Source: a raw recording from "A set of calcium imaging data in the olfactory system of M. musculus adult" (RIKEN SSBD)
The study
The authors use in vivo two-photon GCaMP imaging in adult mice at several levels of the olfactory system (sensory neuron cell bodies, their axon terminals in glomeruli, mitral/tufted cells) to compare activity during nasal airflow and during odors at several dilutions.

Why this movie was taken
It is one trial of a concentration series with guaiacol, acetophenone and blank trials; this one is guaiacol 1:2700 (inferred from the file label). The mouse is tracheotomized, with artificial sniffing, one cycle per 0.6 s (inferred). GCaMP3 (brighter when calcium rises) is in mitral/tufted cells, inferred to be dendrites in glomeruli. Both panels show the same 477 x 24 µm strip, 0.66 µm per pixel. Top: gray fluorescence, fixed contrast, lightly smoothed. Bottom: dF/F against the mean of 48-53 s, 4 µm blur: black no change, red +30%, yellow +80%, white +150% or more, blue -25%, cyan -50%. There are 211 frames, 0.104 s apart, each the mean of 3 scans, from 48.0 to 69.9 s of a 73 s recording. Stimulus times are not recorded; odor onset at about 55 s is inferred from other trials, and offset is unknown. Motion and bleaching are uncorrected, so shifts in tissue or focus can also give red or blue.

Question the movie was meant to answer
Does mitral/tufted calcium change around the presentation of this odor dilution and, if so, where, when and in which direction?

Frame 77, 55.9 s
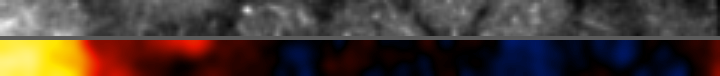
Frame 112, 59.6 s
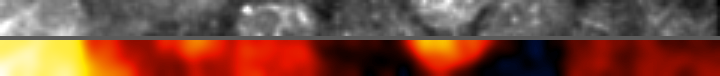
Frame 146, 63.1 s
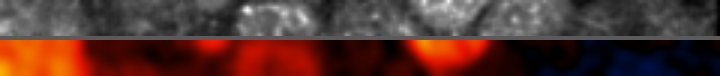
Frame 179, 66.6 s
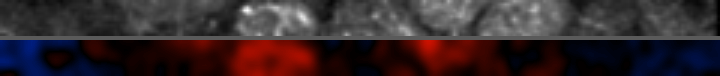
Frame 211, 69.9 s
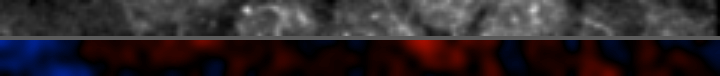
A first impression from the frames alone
Odor offset splits the glomeruli into a fast-off and a slow-off group, and the split does not mirror the order of recruitment. Seen: between 61.8 and 62.4 s, about one sniff, the tissue bordering the first responder collapses from roughly 40-50% to about 10%, and the far-end domains fall from about 25% to near 5-10%. The first responder is still near 50-60% at 62.4 s and takes about 4 s to reach baseline. The cup-shaped and bright-rimmed glomeruli also decline over seconds. Inference: if a falling residual odor concentration acted on receptors differing only in affinity, the last recruited should switch off first. The far-end, cup-shaped and bright-rimmed glomeruli all joined in the same second sniff, yet only the far end is fast-off. Something specific to each glomerulus (receptor unbinding, transduction after-current, recurrent excitation or inhibition) probably sets the offset. The neighbour's collapse while the first responder stays bright also means its signal was not mainly scattered light from the first responder.

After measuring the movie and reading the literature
Glomeruli switch off at different speeds after odor
When an odor stops, neighbouring relay stations in one mouse's smell centre fall silent at different speeds, but the speeds change with dose and odor, part of the reported split depends on how the baseline is chosen, and such diversity is already in print.

When guaiacol stops, calcium in mitral/tufted dendrites leaves the glomeruli of this strip at different speeds. The numbers in the report are real: at 1:2700 far domain 2 falls from 0.22 to 0.04 in two sniffs, while the first responder goes from 1.02 to 0.63 and needs about four seconds. The clearest contrast is far domain 2 against the first responder, separate under either baseline. The values form a graded series, not two groups, and offset does not simply reverse onset: at the same first-responder level the cup reads 0.01 on the rise and 0.32 on the fall.

Much of the first reader's account weakens under test. The first responder and its neighbour decay together at 1:8100, so that split appears in 1 of 2 guaiacol movies. Between 54 and 76% of the neighbour's plateau looks like signal shared with the first responder; only a remainder collapses within about two sniffs. The far end carries valve-linked steps in the blank and in both acetophenone movies, and its decay depends on the baseline: far domain 1 is as slow as the first responder when the late baseline is used. In this movie the cup and the first responder overlap for the first three seconds; the cup exceeds it only in the late tail.

What survives best is the cup at 1:8100. It rises more slowly and responds half as strongly, yet has a time constant of 3.3 s (2.5-4.2) against 1.3 s, wherever the region is drawn. It outlasts the first responder over the whole decay in 1 of 2 guaiacol movies and in the late tail in 2 of 2. Saturation of the indicator would give the opposite. Affinity alone would too, if a weaker, later response means lower sensitivity, which was not measured. Nor is the speed fixed: the cup is slow after acetophenone 1:100 and fast (0.68 s) after 1:2700. The first responder's tail stays locked to sniffs, so lingering odor probably contributes. The cause is untested. Averaging three scans and blurring by 4 µm could mix neighbours but not create differences of seconds.

The test needs repeats, dose thresholds, an odor and flow record, and imaging of the sensory input; none is available. The source paper could not be read. Glutamate imaging in PMC8059884 already describes rapid and slow returns after offset that differ between glomeruli and odors. This is a new case of known diversity, from one mouse and single trials.

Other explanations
1. Residual odor with affinity differences only: predicts that the less sensitive glomerulus stops first. The cup speaks against it in 1 of 2 guaiacol movies over the whole decay and 2 of 2 late, provided that slower, smaller responses mean lower sensitivity (untested). As sole cause about 20%; as a component about 70%.

2. Airflow/valve step in the far end: partly shown. In the blank far1 sinks to -0.09 and jumps to +0.14 at about 61.9 s; in both acetophenone movies it sits near -0.12 and jumps at 61.0-61.2 s. Blank subtraction keeps the far end fast (0.54-0.57 then 0.17-0.22) but a late baseline makes far1 slow. About 50% that it materially shapes the far-end offset.

3. Shared light or overlapping dendrites in the border: 54-76% of its plateau. Likely, about 65%. Against it as the whole account: a constant fraction leaves residuals of +0.07 then -0.06.

4. Indicator nonlinearity: may stretch the brightest decays, including the first responder at 1:2700; cannot make the dimmer cup slower at 1:8100.

5. Motion, bleaching, spontaneous events: shifts too small; slow baseline drift alters late tails of first responder and far end (cup excess at 65.5 s falls from 0.35 to 0.21 with a late baseline); spontaneous events affect the rim.

6. Fixed trait of each glomerulus (the reader's strongest form): contradicted by 2 of 2 glomeruli that could be compared across conditions, the cup and the first responder.

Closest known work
Nearest, opened: PMC8059884. Glutamate imaging on mitral/tufted dendrites in mouse glomeruli with artificial inhalation. Same: some responses 'returned rapidly to baseline', others were 'prolonged increases that returned slowly to baseline after odorant offset'; patterns varied between glomeruli for one odorant and between odorants for one glomerulus; concentration altered dynamics; calcium followed glutamate. Left as new: only the side-by-side comparison of offset speed with onset order, in one mouse and single trials.

PMC13066794 (opened): mitral/tufted glomerular calcium with OFF activity lasting seconds; acetophenone among odors; fixed concentrations, inverted OFF patterns rather than decay order.

PMC7073388 (opened): measures glomerular decay times; compares homologous pairs.

PMC6768483 (opened): pressure changes at the odor tube evoke glomerular responses, like the steps in the blank.

PMC3578271 (opened): OFF responses in juxtaglomerular cells. PMC4219419 (opened): decay differs by cell type; no OFF responses in almost 1000 tufted cell-odor pairs. PMC3610170 (opened): time courses predicted by summing sniff responses.

Not opened, abstracts only: PMC6597857, PMC8578712, PMC8127944, PMC5517565.

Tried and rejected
- Two classes: values are graded and the first responder changes class with dose.
- Cup slower than first responder throughout this movie: not shown; intervals overlap and the early difference with a late baseline is -0.04 to 0.10.
- Far end as a firm fast class: depends on baseline.
- Border as an independent fast glomerulus: 54-76% shared.
- Free-baseline fit of the cup at 1:8100 (6.73 s): baseline ran to its bound; replaced by the fixed-baseline 3.30 s. Likewise the cup at acetophenone 1:100 (7.99 s) is replaced by 5.8 s.
- ROI placement: halves, core and 4-pixel moves change nothing for cup and first responder at 1:8100.
- Rim at acetophenone 1:2700: not fitted, late rise to about 0.6.
- Registration script in a check failed and was rerun.

